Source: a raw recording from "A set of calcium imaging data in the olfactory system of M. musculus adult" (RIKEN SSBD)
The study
In vivo two-photon GCaMP imaging at several levels of the adult mouse olfactory system, comparing activity during nasal airflow (natural breathing, artificial sniffing or continuous flow) and during odors at several dilutions.

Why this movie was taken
It is one of a series pairing guaiacol or acetophenone with periodic airflow (one artificial sniff per 0.6 s) or continuous airflow. This trial is labelled guaiacol 1:1000, continuous airflow; the odor itself may be pulsed. The olfactory bulb is filmed, with signal attributed to mitral/tufted cells (dendrites in glomeruli, inferred). The GCaMP variant is not recorded. Both panels show the same 509 x 24 µm strip, 0.66 µm per displayed pixel. Top: fluorescence in gray, lightly smoothed. Bottom: dF/F against the mean of 47-52 s, blurred by 4 µm: black no change, red +30%, yellow +80%, white +150% or more, blue -25%, cyan -50%. Frames are 0.106 s apart, each the mean of 3 scans, covering 47.0-68.8 s of a 76 s recording. Odor onset, about 54 s, is inferred from sampled trials in the series, not recorded. Detector offset, motion and bleaching are uncorrected. No structure is labelled, and single cells may not be resolved.

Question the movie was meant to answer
Does fluorescence along the strip change around the odor period under continuous airflow, and if so where, when and in which direction?

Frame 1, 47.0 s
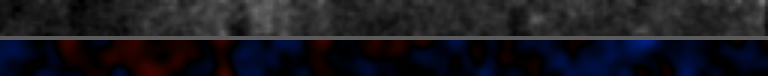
Mitral and tufted cells carry the olfactory bulb's output. Each sends a primary dendrite into one glomerulus, where sensory axons expressing a single odorant receptor release glutamate onto it. Spikes and synaptic input let calcium into the dendrite, and GCaMP reports that calcium as fluorescence. Periglomerular and granule cells inhibit the same dendrites, so an odor can excite one glomerulus while lowering calcium in another. From other work, sensory neurons also respond to airflow itself (PMC8007577), and sniffing normally chops input into bursts. Continuous flow removes that rhythm, so this trial can ask whether guaiacol still drives the output neurons, and whether it excites or suppresses them.

Here, about 7 s before the inferred odor onset, the cells are probably at resting activity. Resting fluorescence is low and uneven along the half-millimetre strip, with brighter stretches that may be dendritic tufts in glomerular neuropil and darker gaps that could be vessels or sparsely labelled tissue; no cell outline can be resolved. Calcium signal sits slightly above its baseline mean in one stretch and slightly below it in others, nearly everywhere by less than 10%. This frame lies inside the baseline window, so such patchiness may be photon noise, small movement or spontaneous firing, and one frame cannot separate them.

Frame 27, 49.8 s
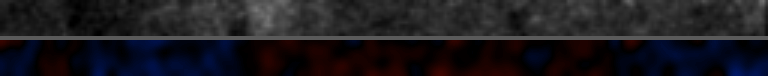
The output neurons stay at rest, with no sustained rise or fall in calcium before the inferred odor onset. Signal over roughly the first third of the strip is above baseline at 49.3 s and below it by 49.8 s, while the far third has swung both ways since 47.0 s. These swings are small, only about 5% when averaged over a stretch, and do not build up anywhere.

The swings often cover 100 µm or more and can reverse within half a second, so photon noise alone, which I offered earlier, is an unlikely explanation for the broad patches, though it can explain the fine speckle. Mitral and tufted dendrites sharing glomeruli could fluctuate together, perhaps driven by airflow or spontaneous input. Pulse- or breathing-related tissue movement in depth could do the same. The brightest stretch and its neighbouring dark gap keep their places, arguing against a large sideways shift. An odor response should therefore outlast these swings or exceed them.

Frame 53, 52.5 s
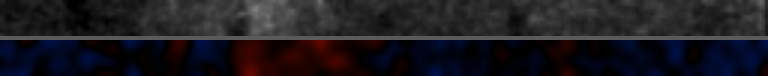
The output neurons still show only brief, unsynchronised fluctuations before the inferred odor onset, and none outlasts the half-second or so between moments compared. Signal rises across much of the first third at 50.2 s and again at 51.6 s, falling back below baseline between. A stretch in the far half rises to nearly 10% at about 52.0 s and fades by 52.5 s, when the brightest stretch and its neighbour are up instead. All stay at or below roughly 10%.

Several of these rises stop or start near the dark gaps and span about 70-100 µm, roughly the width of a mouse glomerulus (median effective diameter about 78 µm, PMC12686850). That favours local compartments, probably dendrites sharing a glomerulus and its spontaneous or airflow-driven input, fluctuating separately. A uniform brightness change would lift all stretches together, though uneven tissue movement in depth could still contribute. The rise at 52.5 s is therefore no sign of odor yet.

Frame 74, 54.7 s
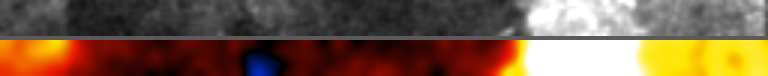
Guaiacol has probably reached the nose, and the output neurons respond abruptly, one compartment after another. The stretch at the far end, beyond the strongest compartment, leads: its calcium is already about 40% above baseline at 54.5 s, peaks just above 100% at 54.6 s and is back near 80% by 54.7 s. About 0.1 s behind it, a roughly 75 µm stretch just beyond the far dark gap jumps from about 10% to the 150% limit of the map, and the opposite end begins to rise, reaching about 50%. Sharp edges between different amplitudes and onset times suggest separate glomeruli, with sensory axons of guaiacol-sensitive receptors probably driving the dendrites in each. The size of the rise and its alignment with existing borders make tissue movement an unlikely cause.

The strongest stretch also rose by just under 10% at 54.0 s but was back at baseline by 54.4 s, so that looks like another spontaneous event.

Most of the middle gains at most about 10-15%, which may be weak input or out-of-focus light from active neuropil. The brightest resting stretch barely joins in, and part of it remains below baseline. It and the stretch across the middle gap had dipped by up to 10% since about 53.2 s, before the excitation, so this cannot yet be called odor-evoked inhibition; it may be a lull in spontaneous activity.

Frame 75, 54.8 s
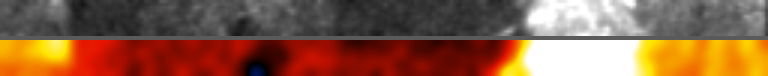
Guaiacol-driven excitation holds in the same compartments and does not spread sideways as a wave. In the 0.1 s since the last frame, calcium in the strongest stretch stays above 150% over baseline, the limit of the map, with its borders in place. Its far neighbour slips from about 80% toward 60%, continuing a decline from its 54.6 s peak, while the opposite end rises from about 50% to 60% next to its sharp edge. These opposite changes are several times the resting frame-to-frame flicker of 2-3%, so the glomeruli probably differ in when their input arrives and how long it lasts. GCaMP decays over hundreds of milliseconds, so the persistence does not yet prove continued firing.

Calcium signal across the middle rises more evenly, to about 15-20%. That is beyond the resting swings and may be weak, slightly later input, but scattered light from active neuropil or a small movement in depth would look similar. The below-baseline patch has shrunk to a small spot, which weakens any case for odor-evoked inhibition there.

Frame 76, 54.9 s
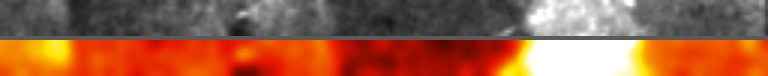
The output neurons in the middle of the strip now seem to join in, about 0.3 s after the strongest compartment. In the 0.1 s since the last frame, calcium in the brightest resting stretch, which held the below-baseline spot, climbs from about 15% to 40%, and the stretch across the middle gap, toward the weaker end, rises from about 20% to nearly 40%. Guaiacol probably excites these glomeruli too, through less sensitive receptors or later input.

The stretch nearest the strongest compartment stays lowest, mostly 15-25%, with a sharp border between it and the rising one. This pattern weakens my suggestion of light scattered from active neuropil. The rise is already several times larger than any resting swing and the borders of the other compartments hold their places, so tissue movement is an unlikely source. A small spot at the edge of the middle gap lights up, perhaps a single dendrite or cell. The loss of the below-baseline spot leaves no evidence of inhibition there.

The strongest compartment still exceeds 150%, while its far neighbour slips again to 40-50%, a much briefer response.

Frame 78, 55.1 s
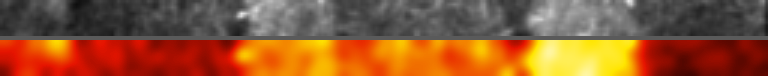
The output neurons split into early and late groups: the compartments that guaiacol excited first are losing calcium while others are still gaining it. The strongest compartment falls from above 150% to about 100% over baseline in 0.2 s, the opposite end eases from about 60% to 35%, and the far neighbour drops from above 40% to about 15%. The stretch between the strongest compartment and the brightest resting one, the lowest at 54.9 s, climbs from about 20% to 50%, and the brightest resting stretch reaches about 60%.

Opposite changes across sharp borders rule out light scattered from the strongest compartment as the main cause of the late rise, and make one shared movement unlikely. Glomeruli probably differ in receptor sensitivity or in when their input arrives. The early fall means drive has dropped at least briefly. A gap between odor pulses would explain a drop shared by the strongest compartment and the opposite end, as would periglomerular inhibition; the far neighbour has been falling since its 54.6 s peak, so its response is simply transient.

The stretch across the middle gap from the brightest one, which I grouped with the late risers, instead falls back to about 20-25%, so its first rise was brief.

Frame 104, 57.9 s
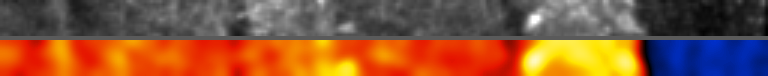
Guaiacol now drives the output neurons in a regular rhythm. Calcium in the strongest compartment peaks again at 55.4, 55.9, 56.5, 57.2 and 57.8 s, about every 0.6 s, at first beyond 150% over baseline and by the last peak about 120%; the troughs between deepen from about 100% to 30%. The opposite end rises and falls in step. The resting tissue showed no such rhythm under continuous airflow, so pulses of odor are its likeliest source and residual breathing is a poor one. Mitral and tufted cells can follow pulsed odor (PMC9145232).

The stretch beside the strongest compartment oscillates just as regularly but about half a cycle later, its peaks growing from 50% to nearly 80%. The stretch across the middle gap follows with a similar delay while ramping from about 15% to 50%, and the brightest resting stretch holds near 60% with little rhythm. Slower sensory input or inhibition timed by the early glomeruli could set these delays.

Beyond the strongest compartment, the far neighbour crosses below baseline at about 55.5 s and reaches roughly -15% by 56.9 s, with hardly any rhythm. This outlasts every resting swing, and a shared movement would have imposed the rhythm there too. Inhibition is plausible, but weaker glutamate input would look the same.

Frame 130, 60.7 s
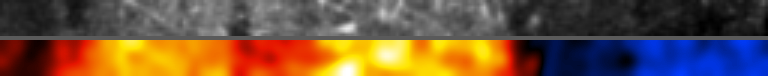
Guaiacol's strongest compartment adapts pulse by pulse while the middle stays strongly active. Its calcium still peaks every 0.6 s, but the peaks shrink steadily, from about 85% over baseline at 58.4 s to 65%, 40% and finally 15-20% at 60.2 s; the troughs between sink from about 20% to zero, and it dips just below baseline by 60.5 s. The opposite end keeps peaking near 40% on the same pulses, so the odor itself has probably not weakened; receptor adaptation, transmitter depletion or growing inhibition within this glomerulus fits better. Small spots at its two edges stay above their surroundings, perhaps dendrites or cells retaining more input.

The stretch beside it keeps alternating with it, swinging between about 35% and 75%, so their opposition recurs on every cycle and is a fixed delay. Across the middle gap, the third stretch oscillates too but climbs overall, from about 50% to 65-75%. The last shared peak is at 60.2 s, about the tenth since onset. By 60.7 s the opposite end has sunk below its earlier troughs, so the pulses may have just ended.

The far neighbour deepens slightly, to nearly -20%, without following the rhythm, so its suppression does not depend on the strongest compartment's moment-to-moment activity.

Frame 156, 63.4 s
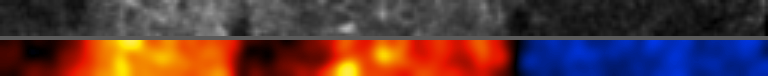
Guaiacol's rhythmic drive has stopped, yet excitation outlasts it in the middle compartments. No compartment shows a 0.6 s peak after 60.2 s, so the odor pulses probably ended then. The opposite end, which followed them, falls to 10-20% over baseline and then about 5%. The strongest compartment slides from about 5-10% below baseline to roughly -15%, matching its far neighbour, and the bright spots at its edges are gone by 61.1 s. Lasting inhibition or loss of its resting input would explain this, though bleaching or slow movement in depth could contribute.

The stretch beside it, instead of dipping again, decays smoothly from nearly 80% to about 40%. Two small spots there keep more calcium, near 70-90%, perhaps individual dendrites or cells with stronger drive. The brightest resting stretch holds near 40% until 61.6 s, then drops to about 12%. The third stretch, across the middle gap, rises to about 75% at 61.6 s and ends near 55-60%, so its drive persists.

These declines take seconds, whereas calcium in the strongest compartment fell by a third or more within 0.3 s between pulses, so indicator decay cannot account for them. Input must be continuing, perhaps from lingering odor or sustained glutamate release, which in other work can return slowly to baseline after an odor ends (PMC8059884). The far neighbour begins to ease, from about -20% to -16%.

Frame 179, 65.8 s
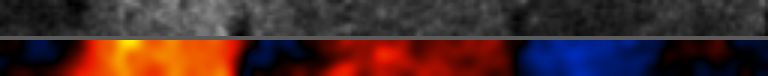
Suppression lifts from the far neighbour but not from the strongest compartment. Calcium in the far neighbour climbs gradually, from about -16% at 63.4 s through -10% near 64.3 s to baseline by 65.8 s, while the strongest compartment remains near -15% right up to their shared border. The far neighbour's suppression thus lasted about 10 s and was reversible, which bleaching cannot explain and shared movement explains poorly. Either inhibition there fades first or its own sensory or spontaneous input returns.

Excitation decays unevenly. The third stretch still holds about 50-65% over baseline, a sustained response that keeps its sharp edge. The stretch beside the strongest compartment drops from about 40% to 20%, unevenly over the whole interval. Its two small spots fade from about 70-90% to 30-35%, one steadily from 63.8 s while the other is back near 65% at 65.4 s, supporting separate dendrites or cells. The opposite end and the brightest resting stretch settle near baseline.

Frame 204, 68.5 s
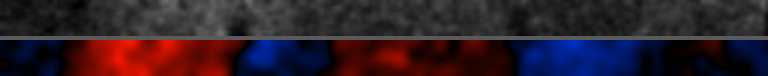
Excitation is now waning in the last strongly active compartment, while suppression appears in the stretch beside it. In the third stretch, calcium falls from about 50% over baseline to 30% at 66.7 s, recovers past 40%, dips to about 25% at 67.3 s, returns to 45% by 67.7 s, then sinks to about 20% by 68.5 s. Its drive probably fluctuates as it fades, rather than simply stopping, and it does so irregularly and more slowly than the earlier 0.6 s rhythm.

Across the middle gap, the brightest resting stretch slips below baseline from about 66 s and reaches roughly -10%, near -15% closest to the gap, at 67.6 s, just as the third stretch recovers. Lateral inhibition or a post-excitatory lull could explain this; one shared brightness change could not.

The strongest compartment stays near -12 to -15%, now about 8 s into its suppression, while the far neighbour stays near baseline or just above. The stretch beside the strongest compartment eases to about 10%, with brief rises of 10% or so at 65.9, 67.0 and 68.1 s. Its two small spots brighten at the same moments, each time less, so those presumed dendrites or cells still receive intermittent, waning input.

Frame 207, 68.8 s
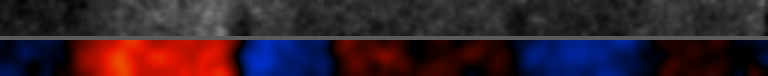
The output neurons in the third stretch regain some calcium rather than continuing their decline. Signal there was about 20% over baseline at 68.5 s and reaches about 25-35% by 68.8 s, nearly all of it gained in the last 0.1 s across most of the stretch. This fits drive that still fluctuates as it fades, but a single-frame rise could also be flicker or slight movement. Across the gap, the brightest resting stretch stays suppressed, now about -12%, which argues against a shared brightness change.

The strongest compartment holds near -12%, while the stretch beside it sits only 5-10% above baseline and the far neighbour flickers around baseline.

Under continuous airflow, then, fluorescence changed in both directions: fast excitation from about 54.5 s, repeated every 0.6 s until about 60.2 s, with local suppression during and after it, and neither fully resolved about 14 s after onset. Pulsed odor probably set the rhythm, and glomerular differences in sensory input and local inhibition the rest, but undocumented odor timing and uncorrected motion and bleaching limit that reading, especially for the small late changes.

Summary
Mitral and tufted cells send dendrites into glomeruli, where sensory axons excite them and periglomerular cells, with granule cells deeper in the bulb, inhibit them. GCaMP reports the resulting calcium. From 47 to about 54 s the output neurons showed only brief fluctuations, mostly within 10%. Guaiacol then probably drove the far end of the strip first, to 40% at 54.5 s and just over 100% at 54.6 s, followed 0.1 s later by its neighbour, the strongest compartment (above 150%), and the opposite end (50-60%). Middle compartments joined 0.3-0.4 s after the strongest. Until 60.2 s the strongest compartment and the opposite end pulsed every 0.6 s, ten peaks in all, while the stretch beside the strongest pulsed half a cycle later. The strongest compartment's peaks shrank to below 20%, and it was suppressed from about 60.5 s to the end. The far neighbour was suppressed from about 55.5 to 65 s, then returned to baseline. The middle compartments outlasted the rhythm by seconds, and one still held 25-35% at 68.8 s. Pulsed odor, with differences in sensory drive and local inhibition, probably explains this.

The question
Yes, fluorescence changes around the inferred odor period, in both directions and by location. Excitation begins abruptly at 54.5-54.7 s, strongest just beyond the far dark gap (54.7 s frame), and reaches the middle by 55.1 s. It recurs about every 0.6 s until 60.2 s. Suppression follows in the far neighbour, then in the strongest compartment (63.4 s frame), and late in the brightest resting stretch (68.8 s frame). The 47.0 s frame shows the much smaller resting swings.

The movie answers where, when and in which direction clearly for the large excitation, but only partly for suppression, since motion and bleaching are uncorrected. Attribution to guaiacol is also partial, because odor timing is inferred and there is no blank. A second guaiacol trial under continuous airflow repeats the same map, order and ten-peak rhythm, starting about 0.5 s later. In both trials the rhythm is absent before onset, so odor pulses are a better source than breathing.

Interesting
1. The far neighbour and the strongest compartment both switch from excitation to suppression lasting at least 8 s, the first after a single transient, the second after ten shrinking pulses. Inhibition may outlast sensory drive, or resting input may fall; in other work, suppressed mitral/tufted calcium nearly always came with suppressed glutamate input (PMC8059884). In a periodic-airflow trial of what appears to be the same field, the far neighbour pulses with the airflow at rest, and guaiacol abolishes that pulsing for about 9 s. I am confident of the reversal but not its cause. Imaging glutamate alongside dendritic calcium, with GABA receptors blocked locally, would separate these.

2. The stretch beside the strongest compartment follows each pulse about 0.3 s late, so the two alternate for the whole odor period. With acetophenone under continuous airflow that same stretch pulses with almost no delay relative to the others, so the lag belongs to the odor-glomerulus pair and not to movement or fixed wiring. Weaker, slower receptor activation or inhibition timed by the early glomeruli could set it. The timing is clear; the mechanism is a guess. Varying the pulse interval, or silencing the strongest glomerulus, would test it.

3. The third stretch ramps up pulse by pulse, peaks near 75% at 61.6 s, more than 1 s after the last pulse, and outlasts the others. Lingering odor, sustained glutamate release or release from inhibition may help. The persistence is clear and recurs in the second trial, but the mechanism is a guess. Repeated trials across dilutions, with sensory-terminal imaging, would show whether the persistence begins in the input.

